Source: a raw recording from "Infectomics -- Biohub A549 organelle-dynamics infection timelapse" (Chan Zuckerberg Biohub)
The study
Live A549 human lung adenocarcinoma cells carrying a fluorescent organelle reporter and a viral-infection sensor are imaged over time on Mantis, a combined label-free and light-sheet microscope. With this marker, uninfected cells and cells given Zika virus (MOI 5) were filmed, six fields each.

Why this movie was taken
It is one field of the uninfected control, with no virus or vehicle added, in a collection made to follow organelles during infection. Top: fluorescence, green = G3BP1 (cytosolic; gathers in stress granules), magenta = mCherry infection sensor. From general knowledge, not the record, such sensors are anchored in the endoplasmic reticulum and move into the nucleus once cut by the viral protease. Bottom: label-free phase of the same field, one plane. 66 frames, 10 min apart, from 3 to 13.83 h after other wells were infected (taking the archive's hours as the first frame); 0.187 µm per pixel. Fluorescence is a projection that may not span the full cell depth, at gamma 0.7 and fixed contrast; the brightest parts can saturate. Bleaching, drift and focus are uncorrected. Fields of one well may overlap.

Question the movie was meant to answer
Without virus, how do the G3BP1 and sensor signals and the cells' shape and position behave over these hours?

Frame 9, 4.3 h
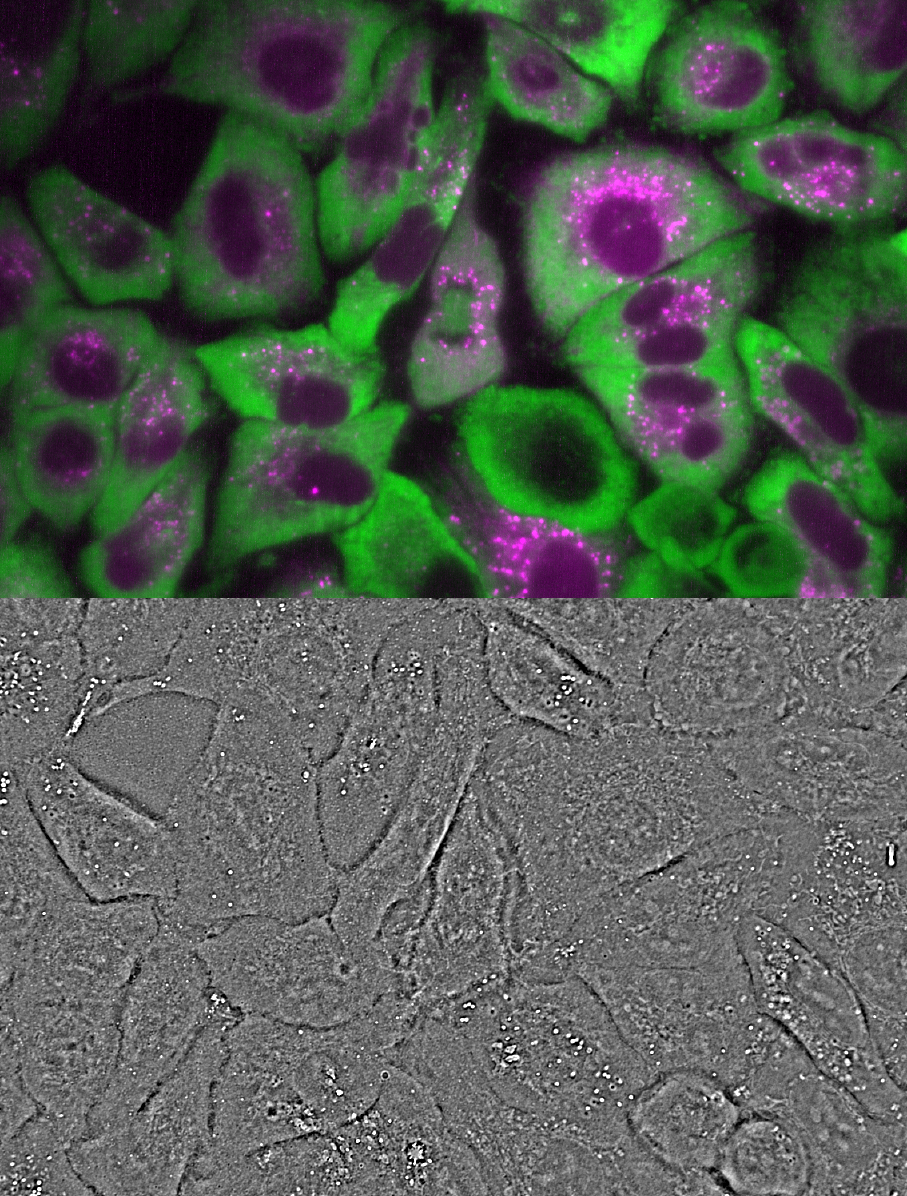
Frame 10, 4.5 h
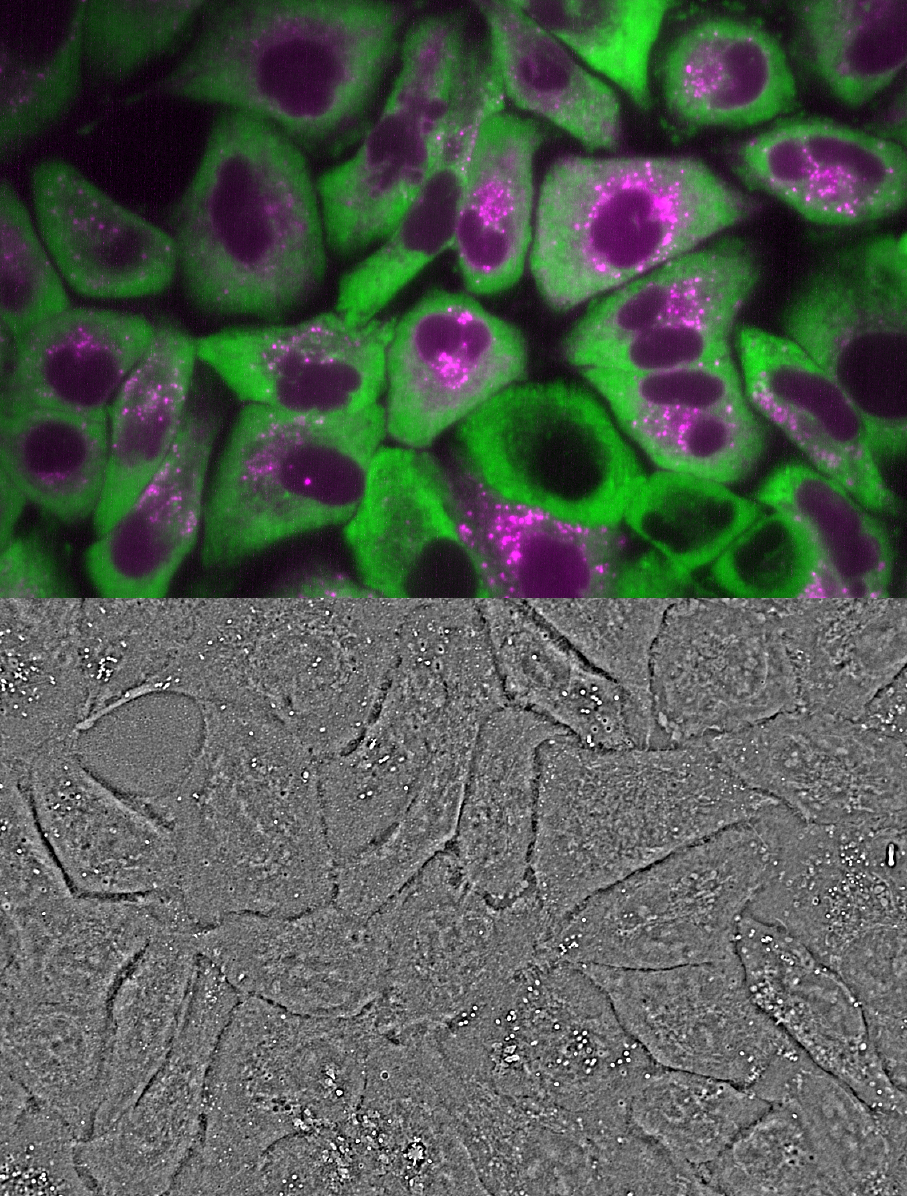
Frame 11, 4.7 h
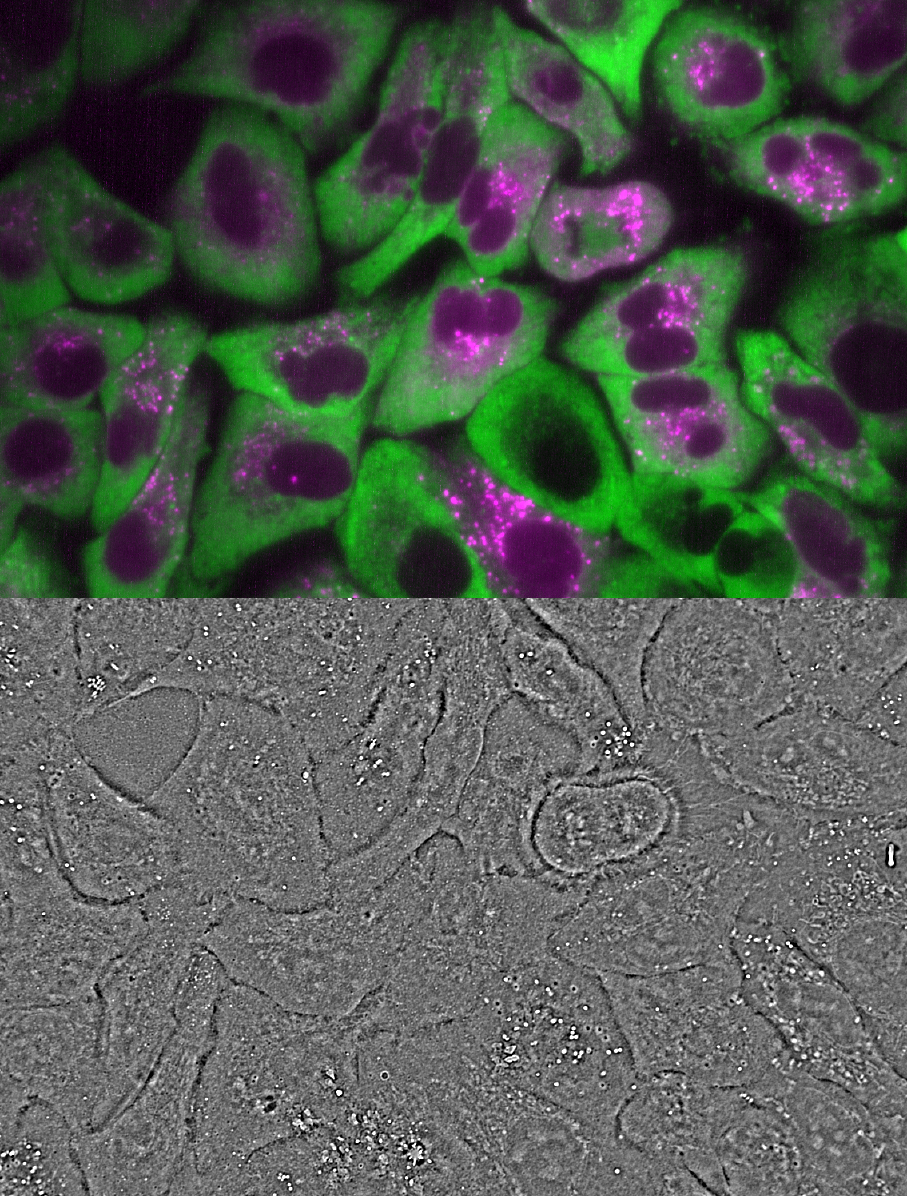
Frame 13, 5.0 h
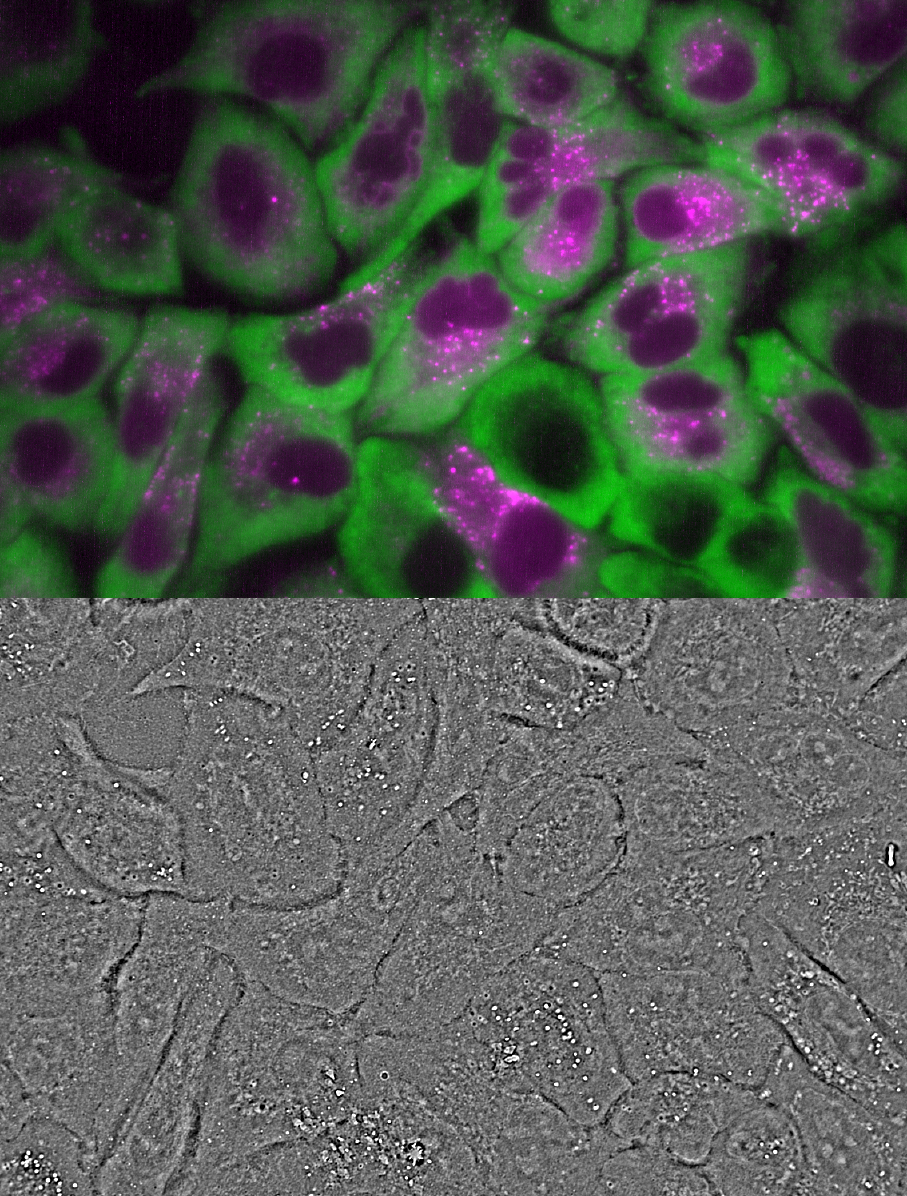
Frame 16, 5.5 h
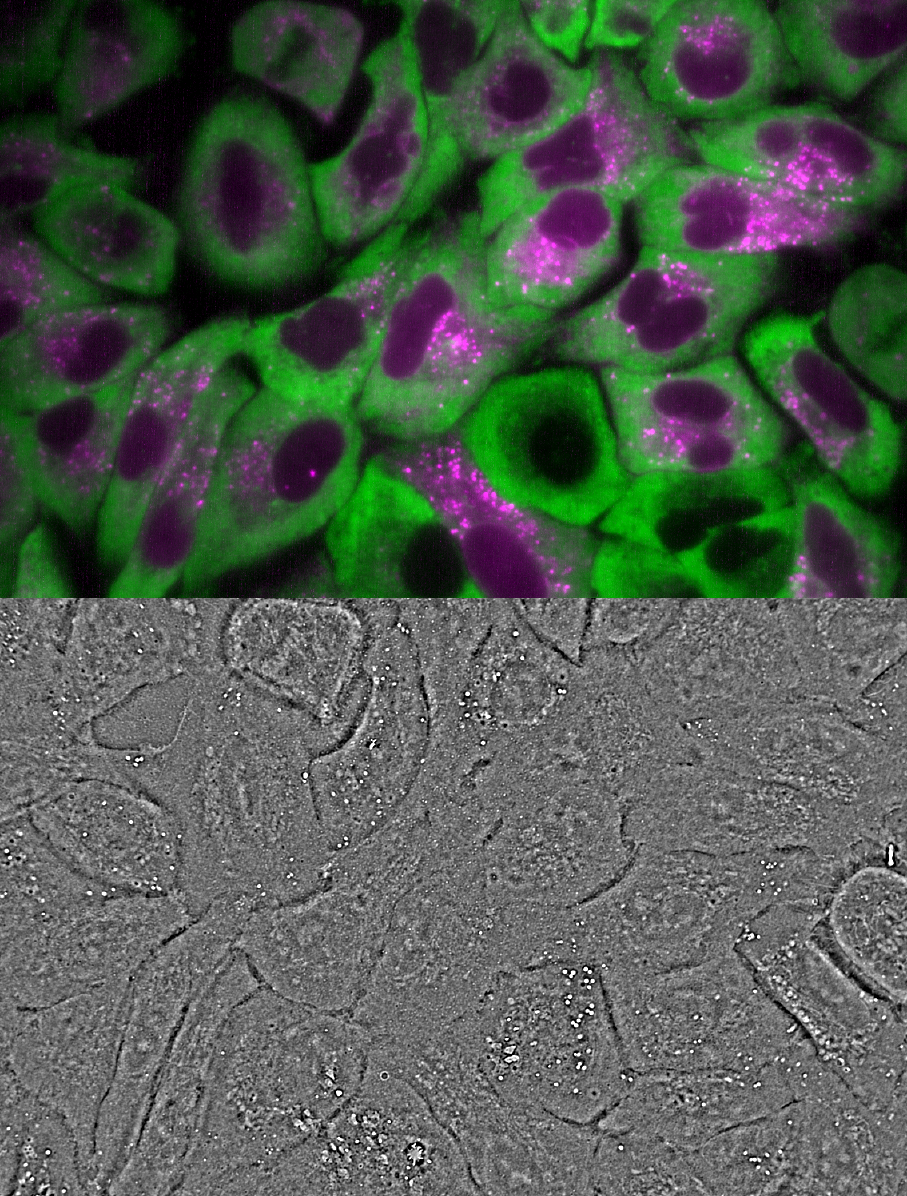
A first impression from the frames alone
A complete birth-to-division cycle fits in about 48 frames, an internal clock that says the stated time base is too short. Seen: the lower daughter born at frames 9-10 can be followed by position, sensor level and nuclear shape to the cell in metaphase at frame 58, so one generation takes about 48 frames (8 h as labelled). Less securely, the top-right pair born at frame 2 seems to give the upper-right divisions at about frames 54 and 60, or 52-58 frames. Established: A549 populations double in roughly a day. Inference: the true interval is nearer 25-30 min than 10 min, which also explains intact nucleus to anaphase in one frame. The earlier notes used mitotic duration only; interdivision time is an independent clock that agrees with it. If right, every hours-after-infection value in the collection is stretched, including sensor onset. A dropped-frame or subsampled export would have the same effect.

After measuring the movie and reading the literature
Cells divide too fast for stated frame interval
In two movies of uninfected lung cancer cells, four cells followed from birth to their next division took 40-58 frames, which is only 7-10 hours at the stated 10 minutes per frame, so the stated time scale is probably too short by about half or more.

The test that would settle this, raw acquisition timestamps, could not be run: the record gives only "10 min apart".

What is seen is firm for one cell. A large central cell divides at frame 9. Its lower daughter, with a two-lobed nucleus and strong sensor signal, was viewed in every frame and in a crop that follows it. Its nucleus smooths, the cell lengthens beside the low-sensor pair, and it is in metaphase at frame 58: 48 frames after birth. The first reader's track is right. The top-right pair born at frame 2 reaches metaphase at frames 54 and 60, after 52 and 58 frames. In a second field of the well one daughter divides after 40 frames, and in a third a pair probably divides after 58-59. So 4 of 4 secure completed cycles, in two fields, took 40-58 frames, or 6.7-9.7 hours as labelled.

About seven other cells born in view did not divide before the film or my view of them ended, after 44-54 frames. A short film selects short cycles. Counting these cells gives a median near 58 frames, but it rests on very few cells. All fields share one well.

Control A549 cells tracked elsewhere double in 19 hours (PMC6039982). From that I infer a spacing near 20-25 minutes, and not better than about 17-30; the first reader's 25-30 is too narrow. Mitosis points the same way: 4 of 5 inspected divisions pass from an intact nucleus to separate daughters in two frames, one in about three. That this is too fast at 10 minutes is general knowledge.

Some evidence does not help. In the infected field sensor is clear in many nuclei by frames 33-40, 8.3-9.5 hours as labelled. A related sensor in another virus and cell line begins near 8 hours, which suits the label. Cell loss looks early for Zika, but the dose differs. A rough division count suggests about 20 minutes and speaks against 30. My automated sensor measure failed in controls.

Projection, contrast and focus cannot change the number of frames between two divisions, but thinning of frames at export can, and would look the same as a wrong label. Frames are not repeated, stage jumps coincide in five movies, and no shared break appears, so an even stretch fits better than one lost block.

If this is right, hours read from these movies are too short by about two-fold. Whether other experiments in the archive are affected is untested. It is a probable metadata or export error, not new biology.

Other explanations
(1) The interval is 10 min and these cells cycle in 7-10 h: about 2%; for it, the record and the sensor timing; against it, the 19 h control doubling of A549. (2) Cell identities are wrong: about 3% for the overall conclusion; the given cell was viewed in every frame, and three other secure lineages agree, two of them followed with every second frame in part. (3) One or more dropped blocks rather than an even stretch: about 5-7%; no correlation break common to all fields, and two-frame mitoses occur both early (8-10, 16-18) and late (50-52, 57-59). Scattered small losses are not excluded. (4) Acquired at 10 min but every second or third frame exported, against acquired at 20-30 min: not separable here, and both are included in the 88%.

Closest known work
Nearest: PMC6039982 (opened, passages), A549 tracked every 6 min, control doubling 19 h; same line and kind of clock, different clone and microscope, no time-base question. PMC9640912 (opened, passages), ER-anchored flavivirus reporter, DENV in U2OS, nuclear from about 8 h, half-maximum about 14 h; different virus and cells. PMC9431523 (opened), ZIKV in A549, impedance falls from about 24 h at MOI 1 and sooner at higher MOI; no MOI 5 value was read. PMC5634699 (opened, passages), no usable cycle time. What is left as new is only the mismatch between this export's time label and its cells.

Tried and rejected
Infection timing as a third clock (other6): sensor clear in many nuclei by frames 33-40, vacuolation and cell loss in 40-62. Sensor onset fits the label at least as well; cell loss at 9.5-13 h labelled looks early against about 24 h at MOI 1, but MOI 5 shifts it. Undecided. Automated nuclear-sensor area rose in uninfected fields too, failing its negative control. Division counts by eye (about 22 in main, about 15 in other3; cell numbers estimated by eye) give doubling near 70-85 frames, 11-14 h as labelled, 23-28 h at 20 min, 34-43 h at 30 min: too rough to fix the interval and against a 30-min one. other3 lineages became ambiguous at frames 38-40. Correlation against lag has no outside time reference. Searches for A549 mitotic duration found nothing usable.

